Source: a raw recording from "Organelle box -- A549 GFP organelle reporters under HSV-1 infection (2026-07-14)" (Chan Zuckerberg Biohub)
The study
Live A549 human lung adenocarcinoma cells, each well carrying one GFP-tagged organelle marker, are left uninfected or infected with mCherry-tagged herpes simplex virus 1 (MOI 3) and imaged every 3 h on a spinning-disk confocal.

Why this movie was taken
It is one field of an uninfected control well (B2), one of 18 control fields filmed with this marker alongside 32 infected ones; it was not chosen for what it shows. Four panels of one field: top left, GFP-tagged EDC4 (P-body marker; the name is doubtful, as the pattern matches ATG101, autophagosome formation sites, on other plates, so two lines may have been swapped); top right, label-free phase, one plane; bottom left, the virus's mCherry channel, one plane (no virus in this well); bottom right, Hoechst (DNA), one plane. GFP is a maximum projection that may not span the cells' whole depth. 0.351 µm per pixel. Seven frames, at 0, 3, 6, 9, 12, 15 and 18 h after virus was added to the infected wells; cells can move, divide or detach unseen between frames. Fluorescence has gamma 0.7 and fixed contrast; the brightest parts can saturate. Bleaching, drift and focus are uncorrected.

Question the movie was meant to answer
Without infection, how do the GFP marker's pattern, the cells and their nuclei look over 18 h, and does anything change?

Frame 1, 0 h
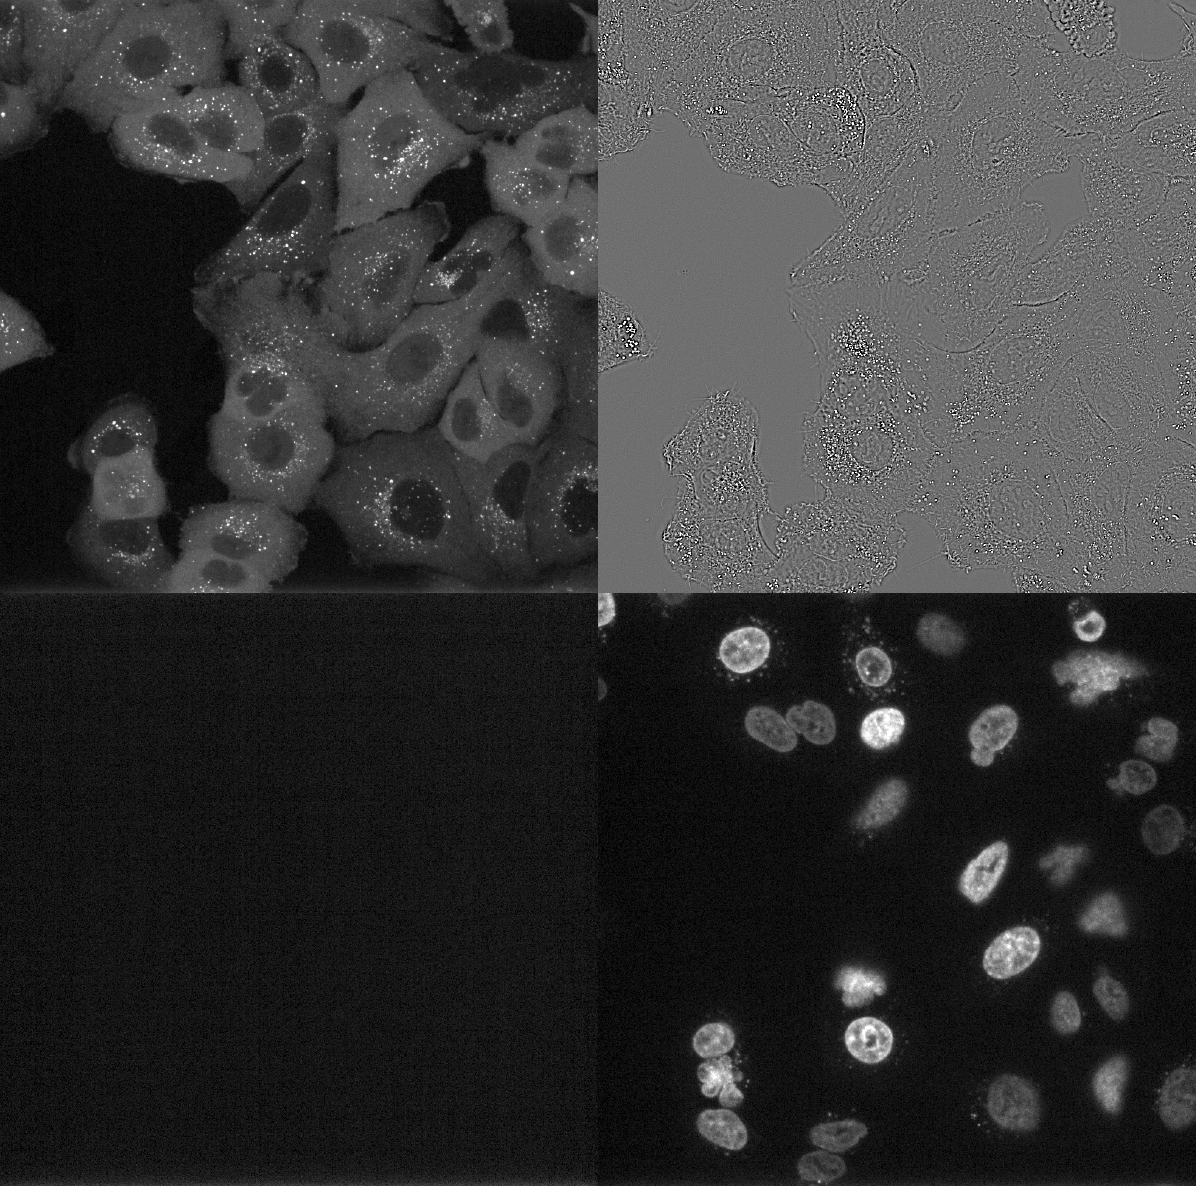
These are A549 lung adenocarcinoma cells, epithelial cells that spread flat and grow as cohesive islands. Their GFP-tagged protein is split between a soluble cytoplasmic pool, largely kept out of the nucleus, and bright puncta. If the tag is on EDC4, a decapping scaffold, the puncta are P-bodies, where repressed mRNAs and decay enzymes condense. If the lines were swapped and it is ATG101, they would be sites where the ULK1 complex starts autophagosomes. I count about 40 puncta per nucleus, often crowded beside it. That is more than the 3 to 9 P-bodies usual in mammalian cells (PMC3534667), but the number varies and a tagged scaffold could raise it, so it does not settle which. Either structure responds to stress, so this uninfected well tests how much the puncta, cells and nuclei change over 18 h without virus.

At the start the cells are mostly attached and well spread, bordering a patch of bare substrate they could later move into. The mCherry channel is empty, as expected. Marker level and puncta number already vary widely between neighbours. Nuclei are varied too: many are smooth ovals, but several are lobed, blebbed or fragmented, probably reflecting the unstable genome of this tumour line and past faulty divisions. Faint Hoechst specks surround some nuclei, perhaps mitochondrial DNA or dye held in lysosomes. One small cell at the island's upper edge has a blebbing margin and a compact, ring-like nucleus. It could be stressed or dying, but it keeps its diffuse marker and puncta and its chromatin is no denser than in several healthy neighbours, so it could equally be re-spreading.

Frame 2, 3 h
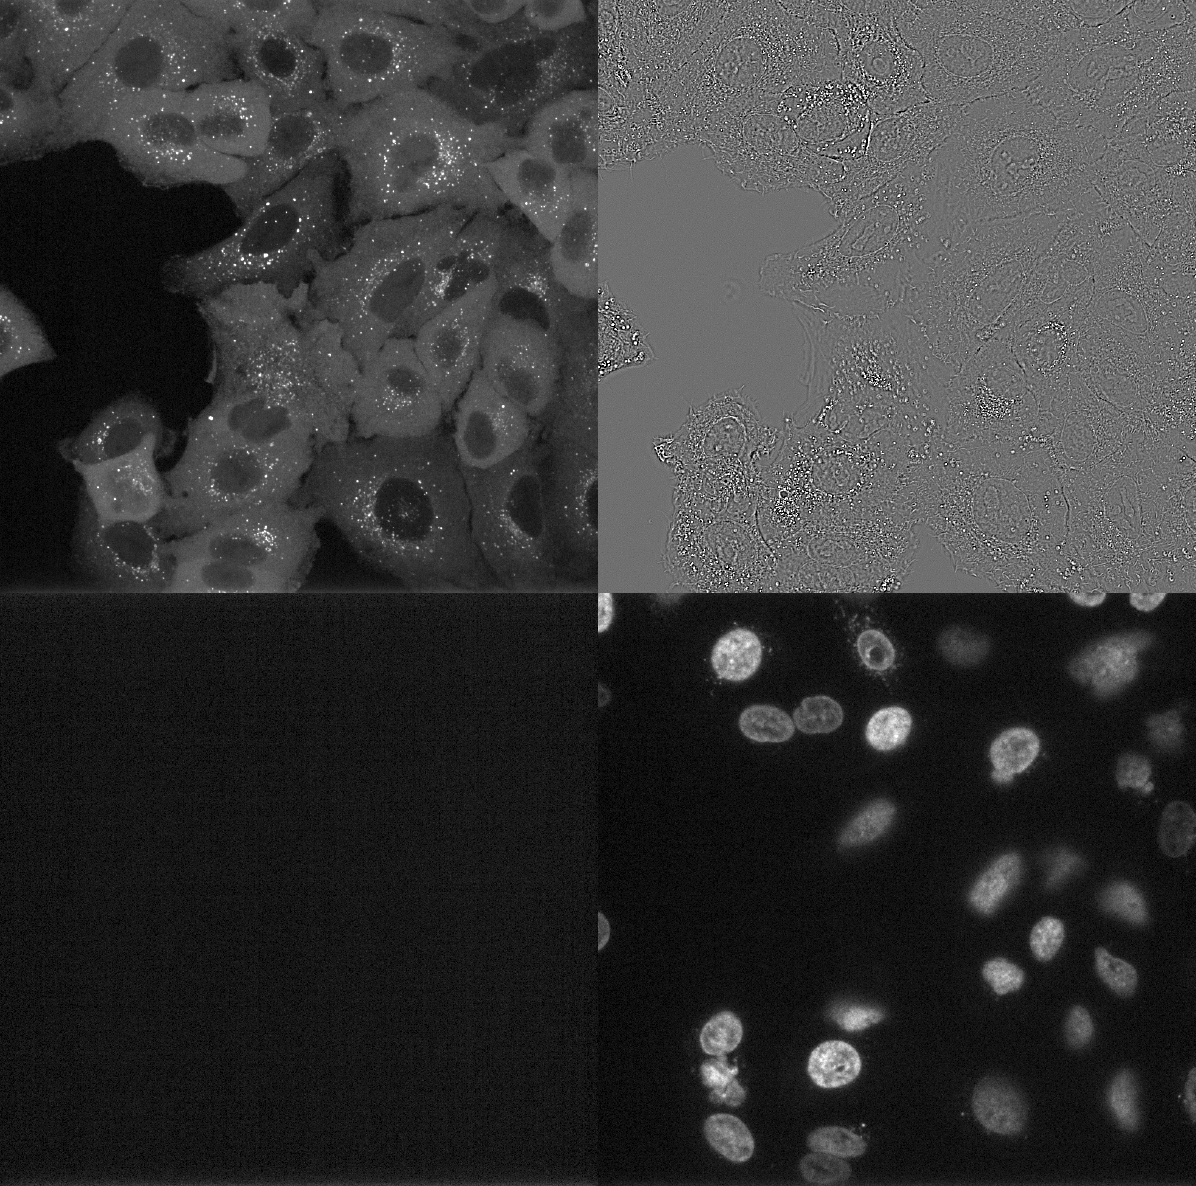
The cells are proliferating and migrating, as healthy uninfected epithelium should. One cell in the island's interior has divided unseen: its large oval nucleus is replaced by two smaller nuclei in adjacent, compact cells, each with roughly half the old footprint. The daughters have already re-formed nuclei that exclude the diffuse marker, and they carry puncta. In other work P-bodies dissolve around mitotic entry and return as the nuclei re-form (PMC3534667), and autophagy is also repressed in mitosis (PMC7138195), so this does not settle the marker's identity.

Cells are spreading over bare substrate, which falls from about 23 to 18% of the field as small gaps inside the island close and cells move into the large patch. One extends a protrusion from the island's edge, while a cell below it has shifted toward the small neighbouring group and almost bridged the gap, probably by lamellipodial crawling.

The small blebbing cell with the ring-like nucleus is no longer where it was, and two cells with ordinary nuclei now sit at that border. It may have moved, divided or detached; nothing here shows which. Puncta total is nearly unchanged, about 1,240 then 1,190, so their density dips by about a tenth, largely because the same cells now cover more area. A blebbed nucleus persists, so that shape is stable rather than an immediate sign of death.

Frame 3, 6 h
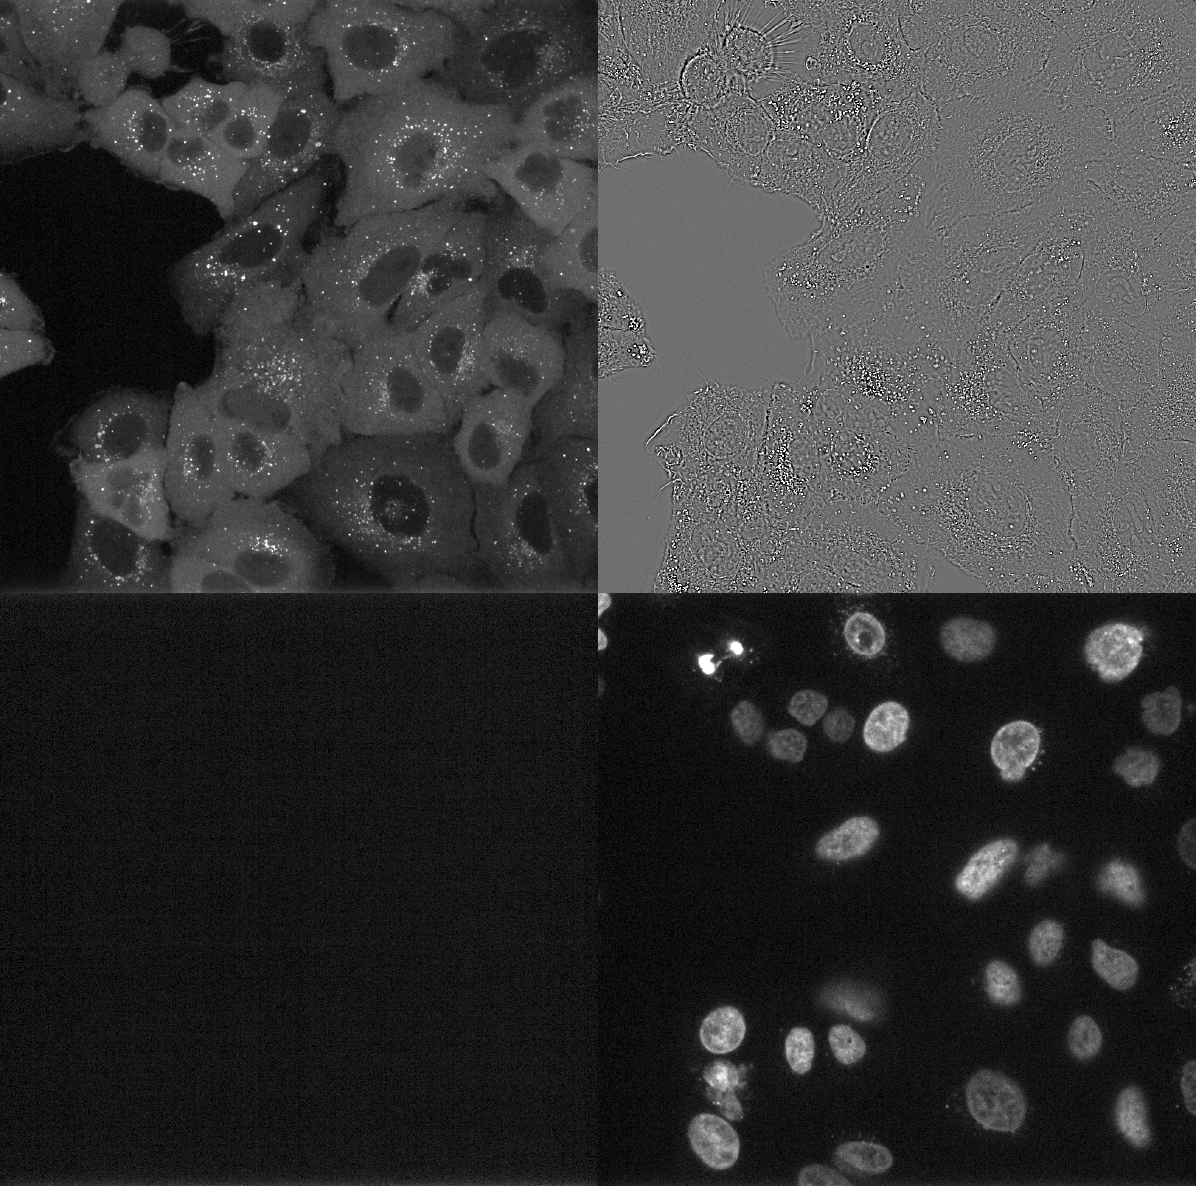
The cells are cycling fast: one is caught in late anaphase or telophase, and at least three other divisions finished unseen. At the island's upper left, a large, bright nucleus has given way to two compact chromatin masses in a pair of rounded halves, still tethered by retraction fibres where the parent was spread. A thin DNA thread joins the masses, probably a chromatin bridge, the kind of segregation fault that can leave blebbed nuclei. Bright puncta drop from about eleven in the parent to one in this pair while the diffuse marker stays level, as if they dissolve or stop forming in mitosis, though rounding may lift some out of the projection.

Just below, two neighbouring nuclei have become four smaller, dimmer ones, and another large nucleus near the lower group is now two. These daughters already carry puncta, so the loss is probably brief, which fits either candidate marker. Across the bare patch, the single cell at the field's edge is now two cells with a new border between them, probably a fourth division, although their nuclei lie out of view.

The lower group has now closed its gap with the island.

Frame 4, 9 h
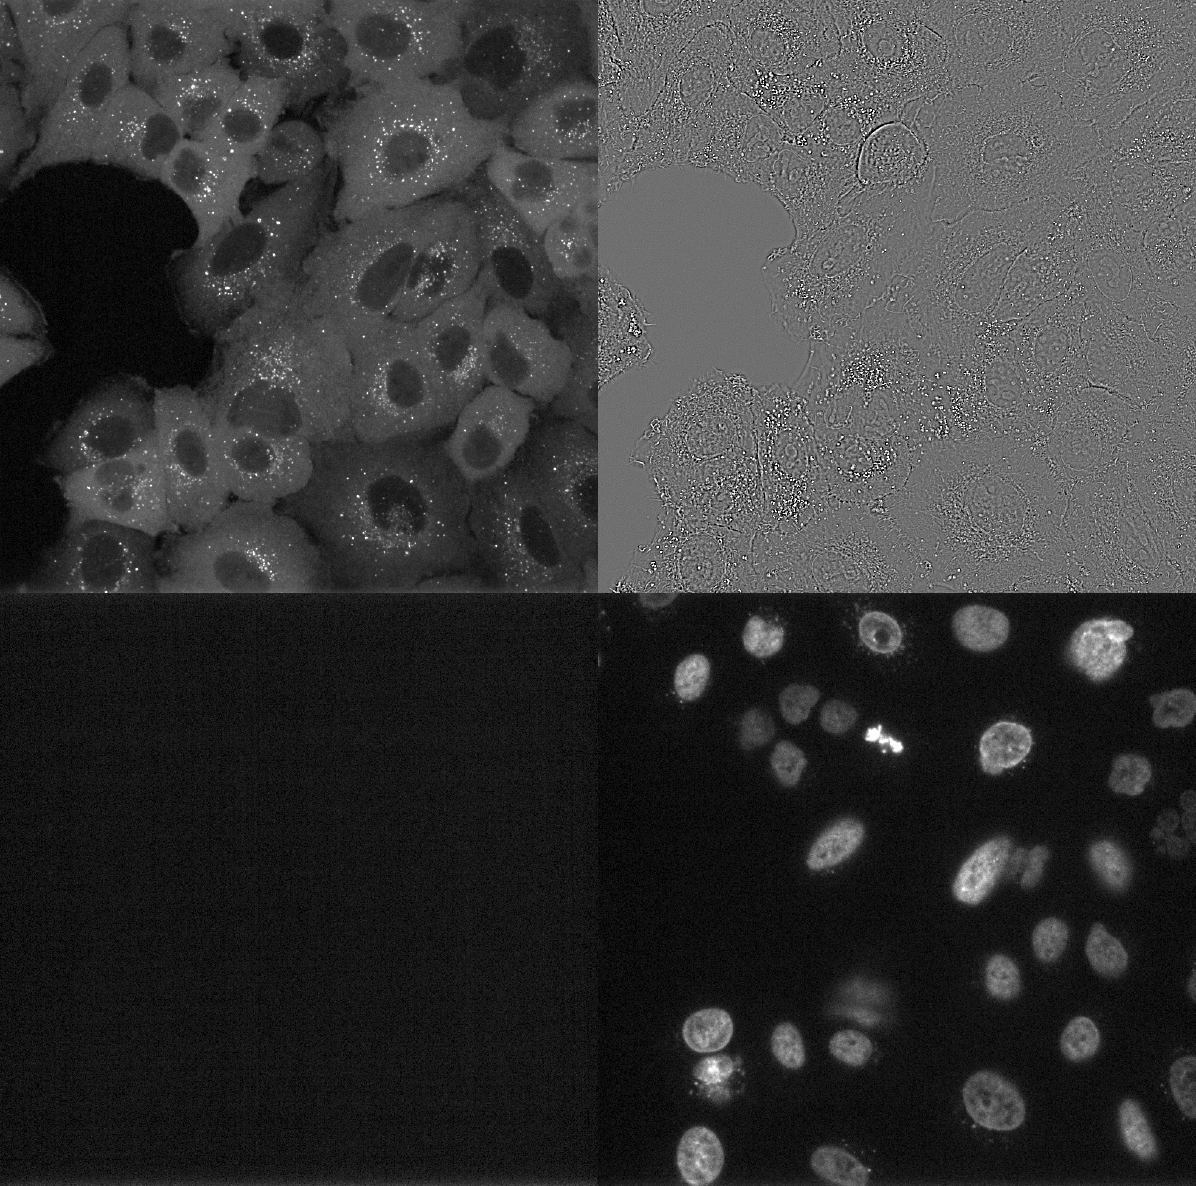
The cells keep cycling, and the pair dividing at 6 h has returned to interphase. Its halves have flattened over the bare pocket where they sat, each with a decondensed nucleus and bright puncta again, so whatever the chromatin thread was, it did not stop them separating. One daughter nucleus is notched, possibly a legacy of that division.

A neighbour that had a smooth oval nucleus and many puncta has rounded up into mitosis. Its chromosomes form an irregular, clumped band, perhaps late alignment or faulty segregation; a dying cell is less likely. Its puncta are depleted but not gone: about five bright ones remain of fifteen, among fainter ones gathered at one side, while its diffuse marker holds level. Seen in both directions, this strengthens the case that puncta are depleted in mitosis and rebuilt afterwards, though not the marker's identity.

At the right edge, where a cell with one smooth nucleus stood at 6 h, a compact cell with similarly strong diffuse marker now holds a cluster of small nuclei. It probably came through a failed or multipolar division, although a cell moving in cannot be excluded. Elsewhere puncta show no uniform change, and the upper island creeps further into the bare patch.

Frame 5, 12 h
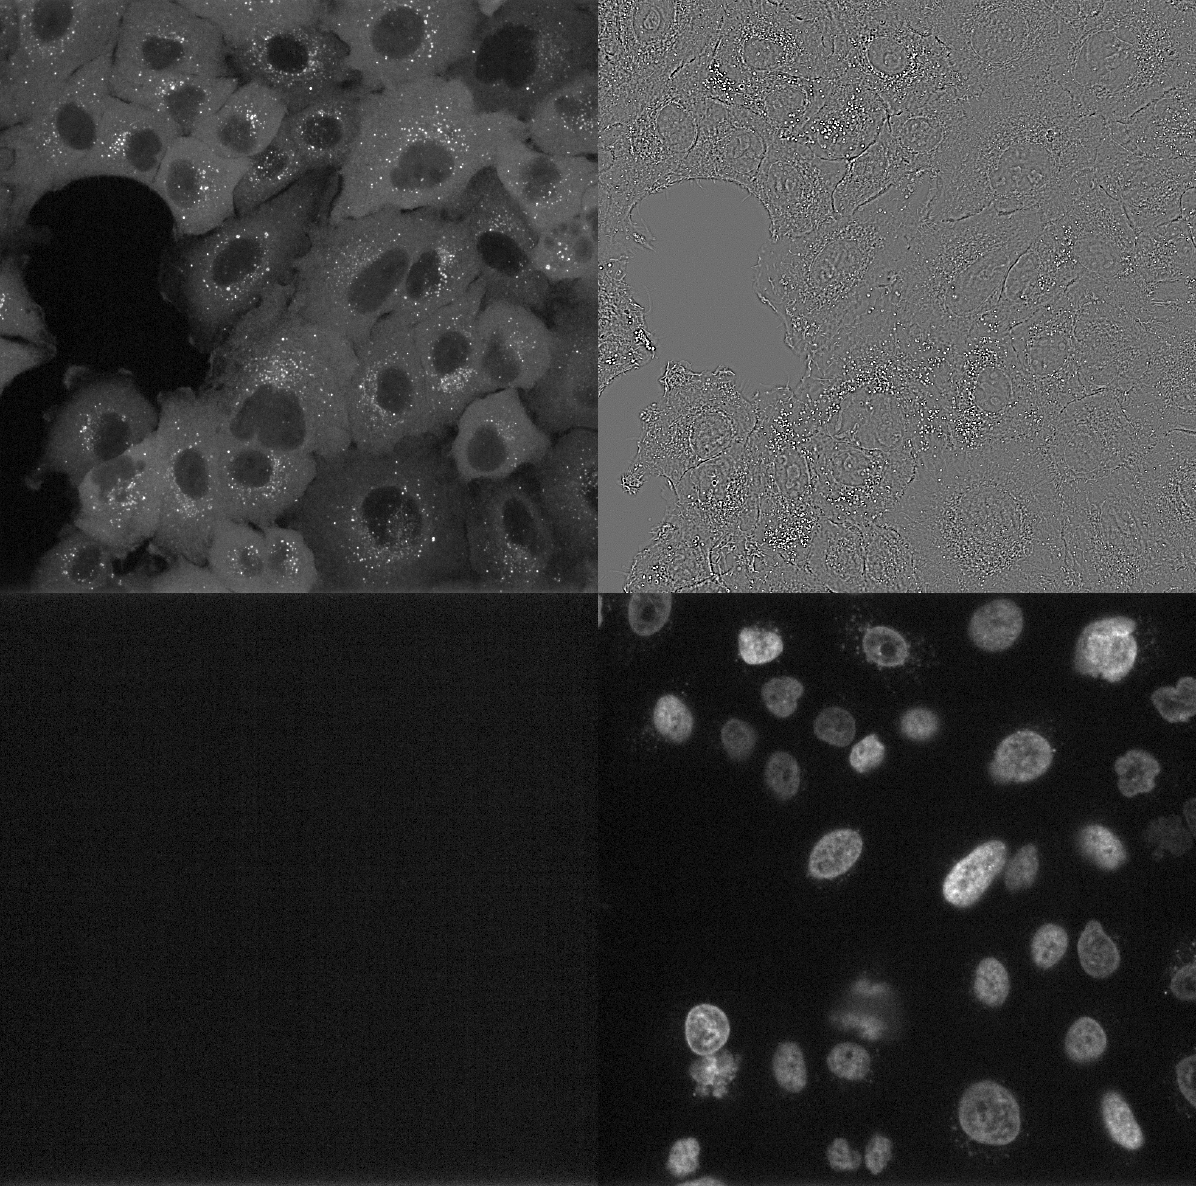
The cell that was rounded up at 9 h has completed mitosis, which supports reading its clumped chromosomes as mitotic rather than dying. It has become two flattened cells with separate, decondensed nuclei, one compact and angular, the other smoother. Both daughters carry bright puncta, often beside the nucleus, so this one lineage now shows puncta before mitosis, few during it and many again within 3 h.

At the island's lower edge another division ran unseen: a large oval nucleus has become two small ones in paired cells, also with puncta. A neighbour there may have divided too, but the field's edge hides the outcome.

The neighbouring notched daughter keeps its notch, and the blebbed nucleus in the lower group persists. By contrast, a nucleus that looked split now appears as one oval, so reshaping, rotation or focus can mimic fragmentation.

The upper island spreads further into the bare patch, and a lower cell extends ruffled protrusions into it. Puncta elsewhere show no shared shift.

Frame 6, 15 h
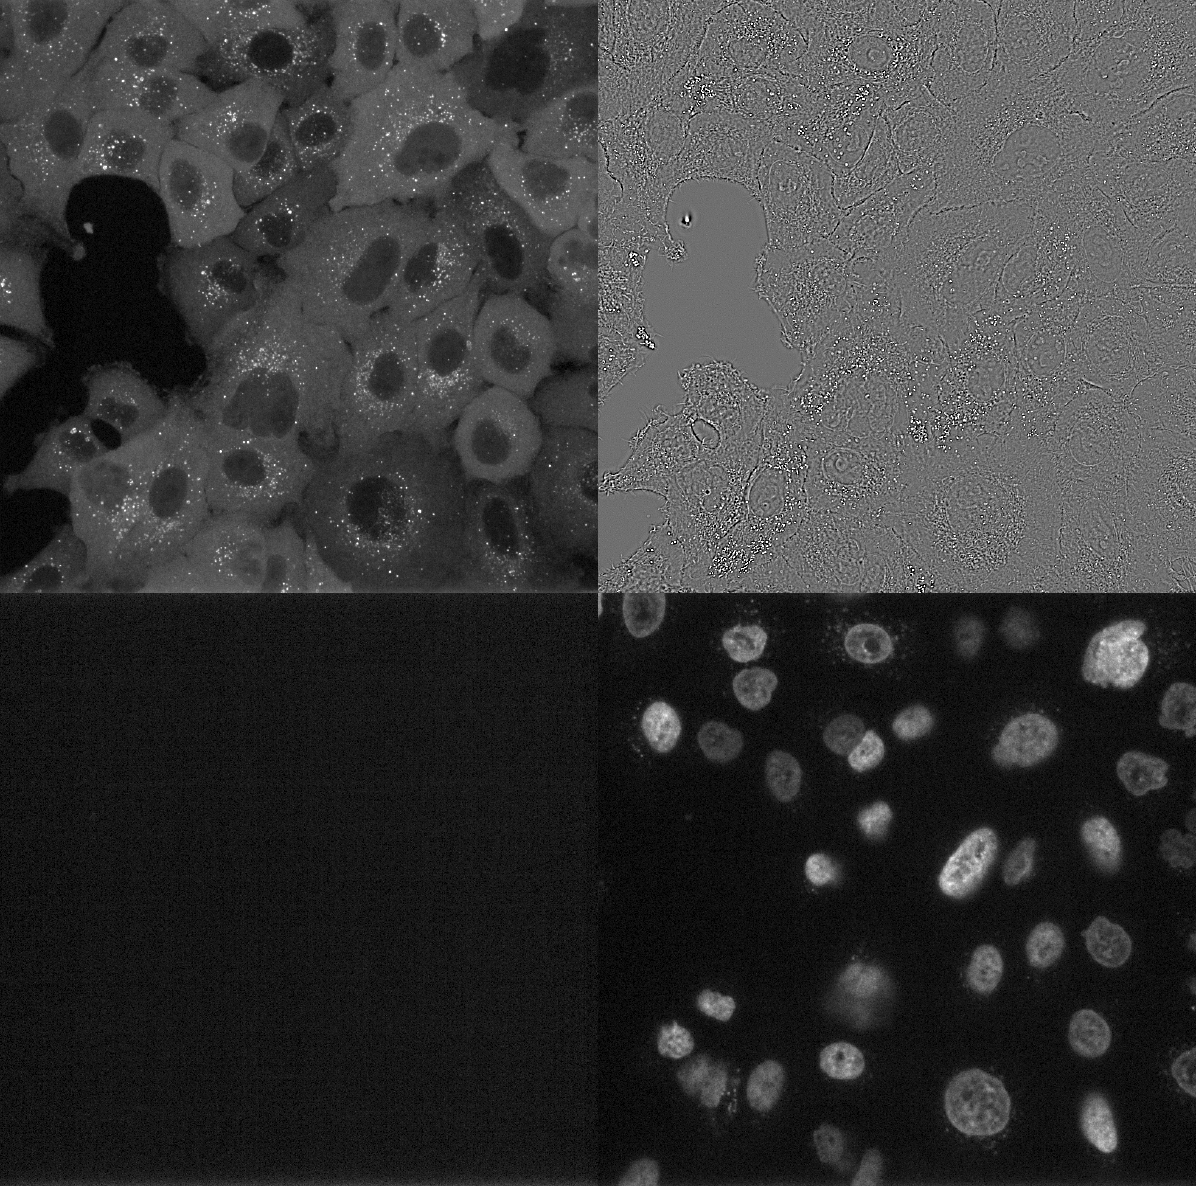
The population keeps dividing: three divisions have finished unseen. At the bare patch's right margin, one large oval nucleus has become two smaller ones in adjacent cells, both with puncta beside the nucleus. Another pair replaces a large nucleus at the island's upper edge. In the lower group, the nucleus beside the blebbed one has also become two, and its daughters flank an oval gap that is probably exposed substrate where they have not resealed, though a vacuole is possible. All six daughters have decondensed nuclei and at least some puncta, in line with rapid rebuilding after mitosis.

The blebbed nucleus itself is dimmer and less fragmented, and a lobed one at the right has smoothed. These shapes are therefore less fixed than I suggested, although focus contributes.

Cells keep narrowing the bare patch. Upper-left cells spread down its side, leaving a small marker-positive fragment off the edge, probably shed cytoplasm, while a lower daughter crawls outward. Puncta show no shared shift.

